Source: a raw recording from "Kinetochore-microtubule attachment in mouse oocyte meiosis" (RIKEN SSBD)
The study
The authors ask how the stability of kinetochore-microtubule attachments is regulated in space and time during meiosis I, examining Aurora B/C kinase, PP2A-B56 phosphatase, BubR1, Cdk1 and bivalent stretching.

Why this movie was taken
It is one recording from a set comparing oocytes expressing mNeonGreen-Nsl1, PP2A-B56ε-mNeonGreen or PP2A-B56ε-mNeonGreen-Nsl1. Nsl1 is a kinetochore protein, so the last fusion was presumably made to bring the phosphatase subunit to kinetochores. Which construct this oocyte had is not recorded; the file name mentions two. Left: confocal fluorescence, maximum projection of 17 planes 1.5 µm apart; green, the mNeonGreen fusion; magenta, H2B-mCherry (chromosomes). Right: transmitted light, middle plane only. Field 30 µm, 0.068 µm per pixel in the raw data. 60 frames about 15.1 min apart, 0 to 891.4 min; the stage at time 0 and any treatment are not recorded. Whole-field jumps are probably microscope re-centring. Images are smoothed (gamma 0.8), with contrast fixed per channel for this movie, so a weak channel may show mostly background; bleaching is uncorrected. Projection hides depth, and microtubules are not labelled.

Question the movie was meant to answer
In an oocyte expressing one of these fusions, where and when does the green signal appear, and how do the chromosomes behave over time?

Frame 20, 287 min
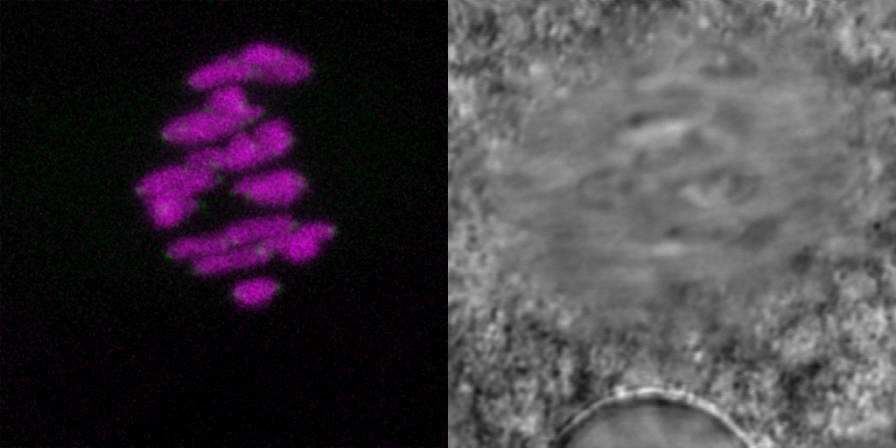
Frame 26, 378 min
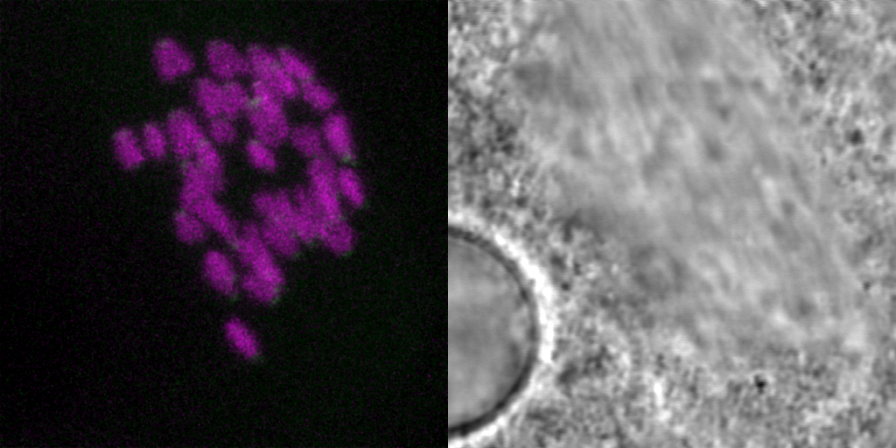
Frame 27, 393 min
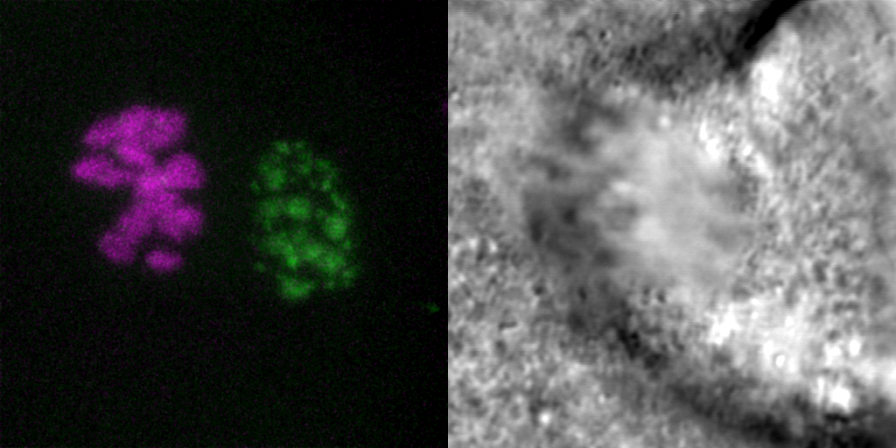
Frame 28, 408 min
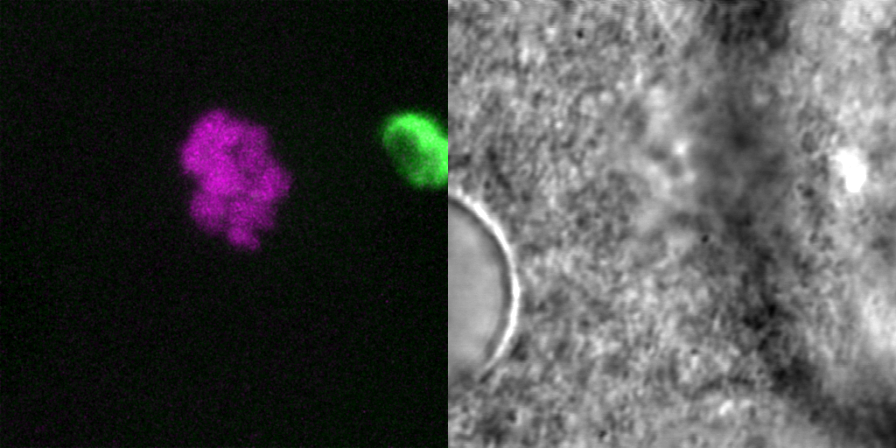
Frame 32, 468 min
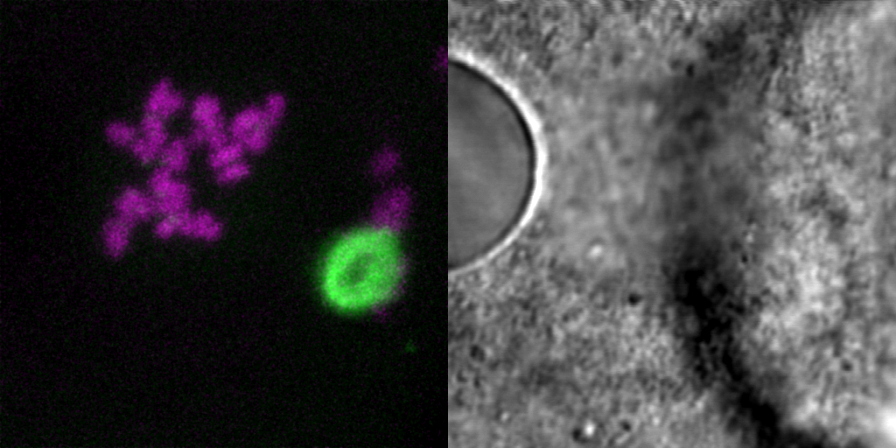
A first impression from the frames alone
The anaphase midzone pool looks too large to be supplied only by fusion leaving the kinetochores. Frames: at 378 min the fusion forms only faint foci on the dyads. By 393 min a patch of about 7 by 11 µm is filled with many foci far brighter than any kinetochore focus, and by 408 min it is a still brighter ring or cap. Inference: faint kinetochore foci could hardly supply this signal in 15 min, so most of it was probably recruited from the diffuse cytoplasmic pool. Kinetochore loss and midzone gain would then be two parallel responses to meiosis I exit, not a simple transfer as the notes suggest. Known: falling Cdk1 activity in anaphase allows several proteins to bind midzone microtubules.

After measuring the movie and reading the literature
Midzone signal exceeds what kinetochore foci held
In three of four mouse eggs filmed, a green-tagged protein (probably a phosphatase subunit) gathers between the separating chromosomes in larger amounts than had been visible at the chromosomes' attachment sites, so most of it probably came from elsewhere, but where from was not tested.

Two limits come first. The source of the midzone protein was not tested: that needs photoconversion. The constructs are not recorded, and Cdk1 was not measured.

What is seen is simple. In three of four oocytes, the green fusion, held in foci on the chromosomes through metaphase, gathers between the separating sets and condenses into a midbody-like body. In the main movie the new patch carries about 16 times the summed green of all foci in the previous frame, with or without undoing the display gamma. In the second oocyte the ratio at first sight is about 6, and in the third 1.5 to 2.5, growing later. Boxes placed at the equator beforehand are nearly empty. So in three of three oocytes with the pool, visible foci hold too little to supply it.

A harsher budget counts all chromosome-associated green, haze included. Main still passes: about 4.9e5 lost against 2.0e6 gained. The second oocyte passes by less, about 0.8e6 against 1.3e6. In the third, chromosomal loss over the 10 min before the band appears (0.7-0.9e6) could cover its first gain, although not its later size of 3.8e6. In that oocyte one 5-min step shows unchanged foci while the equator gains at least 0.63e6. This is the only direct sign that loading does not need release at that moment, and it is one step in one cell. Hence the reading of two parallel responses is partly supported.

The fourth oocyte, with the strongest foci, shows no equatorial peak with its sets about 21 um apart. It probably carries Nsl1 alone, which would tie the pool to B56, but this is one frame and an inferred construct; the main movie shows that the pool can lag separation.

The images are projected, smoothed and clipped. Projection could not create a band absent from the null boxes, but it changes sums about twofold: the third oocyte's band fell from 2.38e6 to 1.18e6 in one step while compacting. It hides more of a thick midzone than of small foci, so the main ratio is probably conservative. Saturation and the frame edge affect frame 28, not 27.

B56 on the oocyte central spindle is known in worms, and reviews describe redirection from BubR1 to KIF4A. What remains is a mouse oocyte case and a rough budget. The source paper could not be read. A large cytoplasm feeding a midzone is the expected outcome, so interest is modest.

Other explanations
1) Resident foci supply nearly all of it: about 8%. For: foci fade over the same frames. Against: shortfall in 3 of 3. 2) Chromosome-wide release (foci plus haze) or relay through fast-exchanging kinetochores supplies a substantial part: about 35%. For: in other3 the f70-72 loss precedes and can match the first gain; other2 f31 and other3 f73 midzones are below the prior chromosomal total. Against: main and other2 losses fall short, later growth in other3 too. Snapshots cannot exclude a relay. 3) New translation: about 5%. For: green background rises slowly. Against: localised jump within 5-15 min. 4) Display, projection or bleed artefact: about 3% for existence of the pool; for the exact ratios projection matters (about 2x). 5) A property of tag or Nsl1 rather than B56: about 12%. Against: other4, with the strongest foci, has no equatorial peak, but this is one frame and its construct is inferred. 6) Midbody autofluorescence or aggregation: about 4%. Against: an equatorial band in early anaphase in other3.

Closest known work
Nearest opened: PMC7787666. Same: B56 (PPTR-1) faint at kinetochores in metaphase and exclusively on the central spindle in anaphase I of oocytes. Differs: C. elegans; no budget of kinetochore against midzone in the passages read. Left as new: the same kind of pool in mouse oocytes, and a rough count showing the foci hold too little. PMC12357305 (opened): suggests redirection of B56 from BubR1 to KIF4A at anaphase. PMC7108865 (opened): KIF4A binds PP2A-B56, citing Bastos et al. 2014 for the anaphase central spindle; that paper was not found or opened. PMC6398977 (opened): B56 isoforms in mitosis. PMC7072534 (opened): review on mouse oocyte B56; returned passages show no midzone pool. Two further searches gave no mouse oocyte report. PMC6168559 (not opened): Cdk1 inactivation and anaphase in mouse oocytes.

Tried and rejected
First automatic midzone mask: caught chromosomal green before anaphase in other2 and other3; replaced by hand-placed boxes, later checked with null boxes. Low focus threshold in other3: 64 of 106 foci expected by chance; redone at 90 with under 1. 'Midzone exceeds all chromosomal green': holds in main, fails at first appearance in other2 and other3, so dropped as a general claim. Gamma, general exposure, bleed-through: tested, not the cause. Cytoplasmic depletion: not measurable (clipped black level, moving depth). Measured and unhelpful: main f26 has sets 8.4 um apart with equatorial excess of only 5, so the pool can lag separation and a single blank frame, as in other4, is weak evidence although its sets are 21 um apart. The f71 set-separation value is not meaningful because the sets were not yet resolved.

